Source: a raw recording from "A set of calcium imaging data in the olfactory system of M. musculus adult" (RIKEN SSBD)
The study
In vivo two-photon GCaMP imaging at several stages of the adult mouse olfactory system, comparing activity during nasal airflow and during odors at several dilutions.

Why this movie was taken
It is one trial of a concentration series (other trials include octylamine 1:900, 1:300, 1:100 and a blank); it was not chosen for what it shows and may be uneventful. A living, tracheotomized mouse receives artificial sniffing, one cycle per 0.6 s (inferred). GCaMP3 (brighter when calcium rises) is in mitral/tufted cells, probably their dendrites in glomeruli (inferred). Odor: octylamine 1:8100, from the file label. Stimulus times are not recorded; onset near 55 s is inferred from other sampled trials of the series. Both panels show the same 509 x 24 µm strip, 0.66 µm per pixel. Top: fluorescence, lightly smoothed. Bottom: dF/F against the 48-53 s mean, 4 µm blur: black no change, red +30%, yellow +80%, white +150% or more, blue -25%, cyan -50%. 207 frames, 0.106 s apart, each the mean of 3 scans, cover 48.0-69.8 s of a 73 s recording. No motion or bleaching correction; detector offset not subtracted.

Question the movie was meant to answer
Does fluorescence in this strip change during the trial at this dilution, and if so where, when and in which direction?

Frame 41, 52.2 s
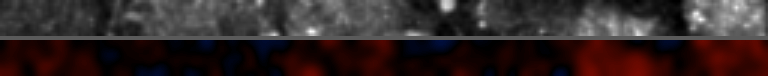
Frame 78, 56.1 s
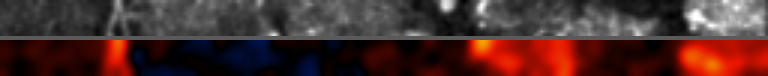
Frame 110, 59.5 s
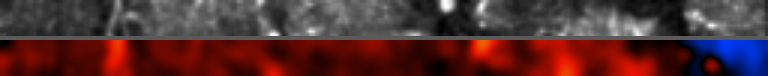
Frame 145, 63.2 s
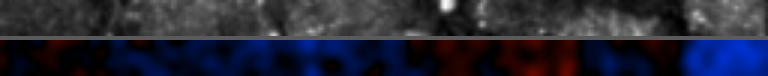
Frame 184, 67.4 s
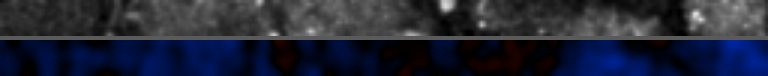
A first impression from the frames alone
Weakest odor gives the larger first excitation; response falls or reverses at higher concentration. From the comparison in the summary: the outermost tufts' first rise is about 36% here but 9-15% at 1:900 to 1:100, and the inner patch goes from about +16% here to -16% at 1:100. Seen here: strong early excitation of the outer patch turns into suppression about 2 s after onset. Inference: an excitation favoured by dilute odor may be curtailed by inhibition that grows with concentration, so the slow turnover here and the smaller rise at higher dose could share a cause. Similar non-monotonic curves are known, so what is unusual is the link between the time course and the dose curve. One trial per dilution and trial order leave this open.

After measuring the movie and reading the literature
Weakest smell excites one brain patch most
In one mouse, with one trial per dose, the most dilute octylamine excited two neighbouring patches of the smell centre more than stronger doses did, but the idea that one growing inhibition explains both the dose effect and the timing fails in the main patch.

Some tests decide this question and cannot be run here: shuffled repeats, imaging of receptor axons, and block of inhibition. The one prediction that can be tested came out against the first reader's mechanism.

Mitral and tufted cells carry the output of olfactory-bulb glomeruli. A stronger odor often recruits more inhibition among glomeruli, so the output of one glomerulus need not grow with dose. The first reader saw the largest early excitation at the most dilute octylamine and proposed that one growing inhibition shapes both the dose curve and the slow turnover.

The observation is real for one mouse and one trial per dose. The outermost patch peaks at +38% at 1:8100 and +11 to +12% at the 3 of 3 stronger doses, with nothing in the blank. Its diffuse part keeps this order in absolute units. Motion, repeated frames and processing do not explain it. The inner patch runs from +16% to -12% with dose and rebounds after the two stronger odors. The effect is local: 9 of 24 tiles are excited most at 1:8100.

The outer patch mixes two bright processes with a diffuse signal. Only the diffuse signal turns clearly negative. It carries most of the dose effect, though whether the processes are truly dose-independent depends on how much diffuse signal is subtracted.

If growing inhibition cut the excitation short, suppression should deepen with dose. In the outer diffuse signal it becomes shallower: -18, -15, -13, then +3%. Turnover is slightly earlier at the two middle doses, which favours the reader, but absent during odor at 1:100. The 1:100 trial began with less than half the sniff-locked modulation of the 1:8100 trial, so it is a weak test either way. Baseline shifts hint that dose may track session time, so habituation or residual odor remains possible.

Dose-dependent shortening does appear at px 300-395, where half-decay moves from 61.1 to 57.7 s. It holds in 5 of 13 excited tiles, four of them over this one region; the two weakest doses overlap in noise. Receptor adaptation, inhibition or trial order could each do this.

My preferred reading, at about 0.55, is the familiar one: output that falls as concentration rises, through affinity and inhibition (inferred). PMC11908152 reports such glomeruli as common. PMC4672005 finds that adaptation over sniffs resembles a lower, not a higher, concentration. The source paper could not be found or read.

In sum: a true but ordinary dose effect, a mechanism contradicted where it was proposed, and a small unreplicated lead elsewhere.

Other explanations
1. Session order, habituation or residual odor (about 0.27 as main cause). For: baseline position relative to the blank is +0.02, +0.01, -0.09, -0.18 µm from weak to strong, so dose may track session time (inference). Pre-odor sniff amplitude in the diffuse outer patch is 0.115, 0.085, 0.089, 0.047; the 1:100 trial began in another state and may have had little drive left to suppress, which also weakens the test against the reader's idea. Against: px 474-570 stays responsive; the inner patch's baseline is higher at 1:100 (0.411 against 0.317) and it rebounds. Real trial order is unknown.
2. Receptor-neuron saturation, adaptation or depolarisation block at high dose (about 0.12). For: px 300-395 peaks are similar but half-decay comes earlier with dose. Against: below-baseline suppression in the inner patch needs loss of sniff-locked drive as well.
3. Two overlapping structures in the outer patch. Explains its mixed signal, not the dose trend; the separation depends on how much diffuse signal is subtracted.
4. Motion, scaling, clipping, averaging of 3 scans, 4 µm blur or the excerpt (about 0.03). The same processing was applied to all five movies; averaging and blur can mix the two signals but cannot create a dose difference. Absolute units keep the order in the diffuse patch. The unsubtracted detector offset changes percentages.
5. Solvent or valve response (about 0.03): the blank excites px 150-270 (+0.27), not the outer patch.

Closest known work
Nearest: PMC11908152 (passages opened). Same: mitral/tufted glomerular calcium over odor concentrations; 39% of 915 categorised glomeruli rise then fall, 14% are increasingly suppressed, and some go 'from strongly excited to suppressed' (not shown there). They attribute this to high-affinity input plus rising inhibition and say the fall is not rapid adaptation. Differs: awake, repeated, other odors; not octylamine or artificial sniffing. Left as new: only the odor and preparation, plus the unreplicated shortening described under novel case.
PMC4672005 (passages opened). Adaptation over sniffs resembles LOWERING concentration in mitral/tufted spikes; not the proposed link.
PMC12236928 (passages opened). Odor-recruited suppression of later-activated channels, within one sniff.
PMC5890244 (passages opened). Diverse concentration-dependent excitation and inhibition of sister cells, first sniff only.
PMC4585128 (listing only; not opened). Habituation of glomerular output after 30 s of odor; relevant to the order rival.

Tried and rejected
- Motion: shifts at most about 0.2 µm within a trial; focus change in depth was not measured separately.
- Repeated frames: none. Clipping: 2.3% of tuft-window pixels at 1:8100, which can only understate its rise in gray units.
- dF/F scaling: absolute units on whole sniff cycles keep the diffuse patch's order.
- Failed delivery at higher dose: px 474-570 responds at 4 of 4 doses.
- Solvent or valve: no outer-patch response in the blank.
- One growing-inhibition rule for the outer patch: suppression depth runs opposite to dose.
- A strip-wide dose-dependent shortening: only 5 of 13 excited tiles.
- Dose-independence of the bright processes as a firm claim: it needs near-full subtraction of the diffuse signal, so it is kept only as a possibility.
- Sniff phase at onset differs between trials, but 1:8100 and 1:900 nearly match and the excess spans two to three sniffs.

